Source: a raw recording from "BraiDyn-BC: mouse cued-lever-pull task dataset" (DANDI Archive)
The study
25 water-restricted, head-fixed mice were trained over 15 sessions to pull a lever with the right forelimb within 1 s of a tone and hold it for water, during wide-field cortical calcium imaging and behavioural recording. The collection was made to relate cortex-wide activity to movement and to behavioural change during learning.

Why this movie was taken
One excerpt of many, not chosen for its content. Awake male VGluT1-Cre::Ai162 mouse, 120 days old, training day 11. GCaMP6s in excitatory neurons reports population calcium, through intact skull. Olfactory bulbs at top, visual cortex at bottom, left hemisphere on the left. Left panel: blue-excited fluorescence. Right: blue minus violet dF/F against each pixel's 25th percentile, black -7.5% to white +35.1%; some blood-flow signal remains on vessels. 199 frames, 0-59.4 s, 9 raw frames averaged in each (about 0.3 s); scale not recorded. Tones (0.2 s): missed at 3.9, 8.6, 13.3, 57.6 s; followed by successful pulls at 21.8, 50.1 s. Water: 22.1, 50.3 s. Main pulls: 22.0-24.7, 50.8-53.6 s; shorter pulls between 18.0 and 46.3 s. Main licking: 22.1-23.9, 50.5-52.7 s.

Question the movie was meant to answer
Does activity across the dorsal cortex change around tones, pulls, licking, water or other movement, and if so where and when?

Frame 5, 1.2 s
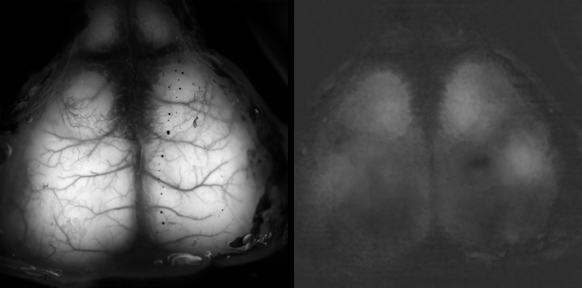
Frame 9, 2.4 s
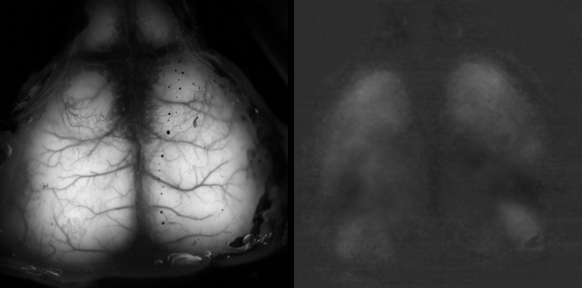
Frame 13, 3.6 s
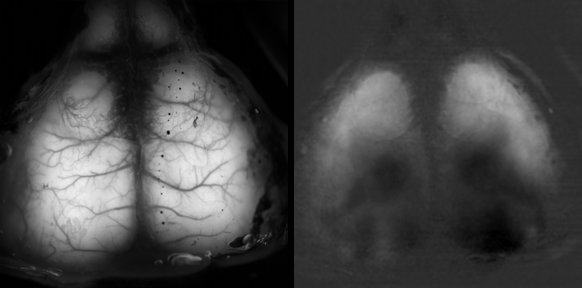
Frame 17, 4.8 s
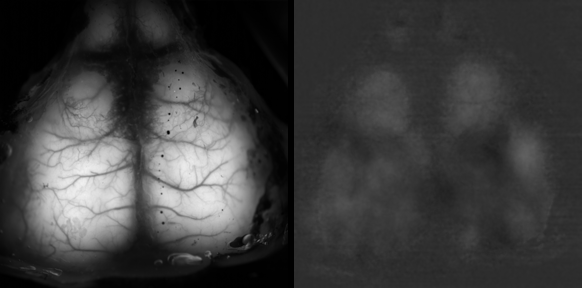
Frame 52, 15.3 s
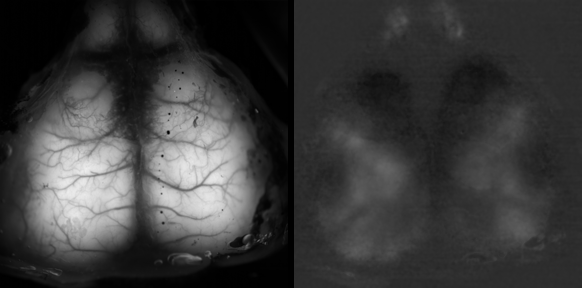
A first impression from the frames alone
Frontal cortex may run a covert waiting cycle that peaks about a second before the expected tone and is fading when it sounds. While body load is only 0.2-0.4 of its session mean, frontal cortex climbs to a peak near 7.5 s and is strongly active again at 11.1-12.9 s, with fading under way at the missed tones at 8.6 and 13.3 s. Similar ramps precede the successful tones (from 20.7 s before 21.8 s, from 48.3 s before 50.1 s), but there the frontal signal is still high when the tone sounds. The first three tones are 4.7 s apart, and the first logged pull starts at 18.0 s, exactly when a fourth tone at that spacing would have been due. One reading is that tone anticipation repeats in frontal cortex without movement, and that success depends on whether the tone lands during the ramp or after it has collapsed. The miss at 3.9 s is a counterexample, because frontal cortex was active then, and slow spontaneous arousal fluctuations could look the same. The frames show the ramps; anticipation is inference.

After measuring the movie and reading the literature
Frontal cortex rises before successful cued pulls
In short clips from four mice doing a tone-cued lever task, activity at the front of the cortex was rising before 8 of 9 tones the animal answered and falling before 17 of 25 tones it missed, but the proposed hidden 'waiting clock' locked to the tones was not demonstrated.

The tests that would settle this, face and paw video, pupil and whole sessions, cannot be run on these clips, and the tone-locking test that could be run did not support the waiting cycle.

Two large bilateral frontal rises are real. They peak near 7.5 and 12.0 s, at about 24% dF/F, and are declining when the missed tones sound at 8.6 and 13.3 s. Raw fluorescence shows them too. But the second runs into movement and licking, low load does not exclude pulls, and the signal at these misses is as high as at the hits; only its direction in the last second differs. Two of four misses in this clip fit, and the one at 3.9 s falls on a rise.

Locking to missed tones is p=0.10 here with three tones. The same mouse on day 1 shows none, and on day 9 a different phase. A tone-free rest movie has equally large, shorter quiet transients. Simple deconvolution puts underlying activity two seconds or more before the tones.

A plainer reading is that the mouse paces its own attempts. The frontal signal rises before 6 of 6 uncued pulls in this clip, and 17 of 25 across task movies. From 28.3 s, setting aside one brief pull, pulls come every 4.3-4.4 s, and the rewarded pull at 50.2 s, 0.1 s after its tone, continues the series. Some hits may be attempts that a tone happened to meet; this is inference. The quiet ramps were twice as large as those at pulls, and three pulls had different maps, which count against it.

The slope idea fares better. Over five movies and four mice, the last two seconds rise before 8 of 9 hits and fall before 17 of 25 misses (AUC 0.84; within-movie p=0.004), while level does not separate them. It survives leaving this movie out and matching time since the last pull. However, the window was chosen after looking, an earlier window gives p=0.06, the global signal does as well in the last second, and slow hits barely exceed uncued pulls (0.63). The effect after removing the global slope is 0.76, but subtraction is inconsistent by movie. Averaging or excerpting is unlikely to create the ramps, but one minute per session limits the claim.

The source paper shows pull-aligned activity; I found no pre-tone hit/miss analysis. Anticipatory motor-cortex increases (PMC8186564), pulls biased to crest or rising phase (PMC9671502) and pre-stimulus state predicting misses (PMC7758730) are published. What is left is slope, rather than level, as a predictor.

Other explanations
1. Covert tone-locked waiting cycle (first reader; about 12%). FOR: two peaks 4.5 s apart, 1.1-1.3 s before tones 4.7 s apart; autocorrelation peak at 4.5 s in main. AGAINST: p=0.10 in main, 0 of 2 same-mouse movies with that phase; main's 4.5 s periodicity comes partly from overt pulls; simple deconvolution puts peak activity at 5.9-6.5 and 11.2 s, about 2 s or more before the tones; the miss at 3.9 s is on a rise.
2. Tone-independent slow arousal or state fluctuation as the whole account (about 20%). FOR: the tone-free rest movie reaches 27% at 5.6 s and 21% at 18.4 s at low load, day-1 quiet periods 14-20%; front and global slopes correlate (r=0.74); in the 1 s window the global signal does as well as frontal (AUC 0.75-0.78 against 0.74) and hindlimb nearly as well (0.72-0.76). AGAINST: rest transients are short (half-width 0.7-0.8 s against 3.0-3.1 s); in the 2 s window frontal exceeds global (0.84 against 0.70), and the frontal slope left after regressing out the global slope still separates outcomes (AUC 0.76, p=0.011, labels shuffled across movies). But subtracting z-scored global signal gives 0.75, 0.0, 0.67 by movie, so frontal specificity is unsettled.
3. Small unlogged face, whisker or sub-1 mm lever movement (not separable; may overlap with the above). FOR: load misses real pulls; barrel and hindlimb cortex follow the first ramp. AGAINST: frontal leads by about a second; no lick or pull is logged at 5-9 s.
4. Processing or blood-flow artefact (under 5%): projection and averaging do not apply beyond 9-frame (0.3 s) averaging and the violet subtraction; raw blue shows the same ramps, vessels do not carry them. The 25th-percentile baseline rescales pixels but cannot make a ramp. Averaging can leak up to about 0.15 s across a tone; shifting the window 0.3 s earlier gives AUC 0.81. The excerpt (one minute per session) does limit the claim: 3 usable missed tones in main, and z-scoring is within clip. Violet channel alone was not available to check.

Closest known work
Nearest: PMC8186564 (opened, extracts): wide-field imaging in mice; in trained animals trial onset is preceded by an anticipatory increase in MOp and MOs, after a fall that coincides with reduced overt movement. Same: covert frontal rise before an expected stimulus. Differs: visual change detection with enforced stillness; the passages read do not relate pre-onset slope to hit or miss.
PMC9671502 (opened, extracts): self-initiated lever pulls under wide-field imaging; fewer body movements before pulls; pulls biased to the crest or rising phase of slow cortical activity; 3 s peaks in inter-pull intervals in some mice. Same: slow phase and self-paced pulls. Differs: no cue, so no cue-phase/outcome test.
PMC7758730 (opened, extracts): pre-stimulus 3-6 Hz power globally higher before misses; mean fluorescence slightly lower before choices. Same: pre-cue state predicts a miss. Differs: oscillation power, not slope.
Left as new: slope rather than level of the slow frontal signal separating answered from missed tones.
Not opened, abstracts only: PMC12851927, PMC12005370, PMC4529742, PMC13496207.

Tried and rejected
Level before tone: AUC 0.33-0.57 over pooled sets, 0.25 in main. Tone phase-locking at misses: not reproduced at the claimed phase. Frontal specificity: mixed (subtraction inconsistent; regression residual AUC 0.76). Common map for all pull ramps: holds for both hits, 37.1 and 32.7 s, not for 28.3, 41.5, 45.8 s. Artefact checks: none found. Regular pulling as a general property: only in part of main. Several windows and ROIs were tried without multiplicity correction, so p values are exploratory.

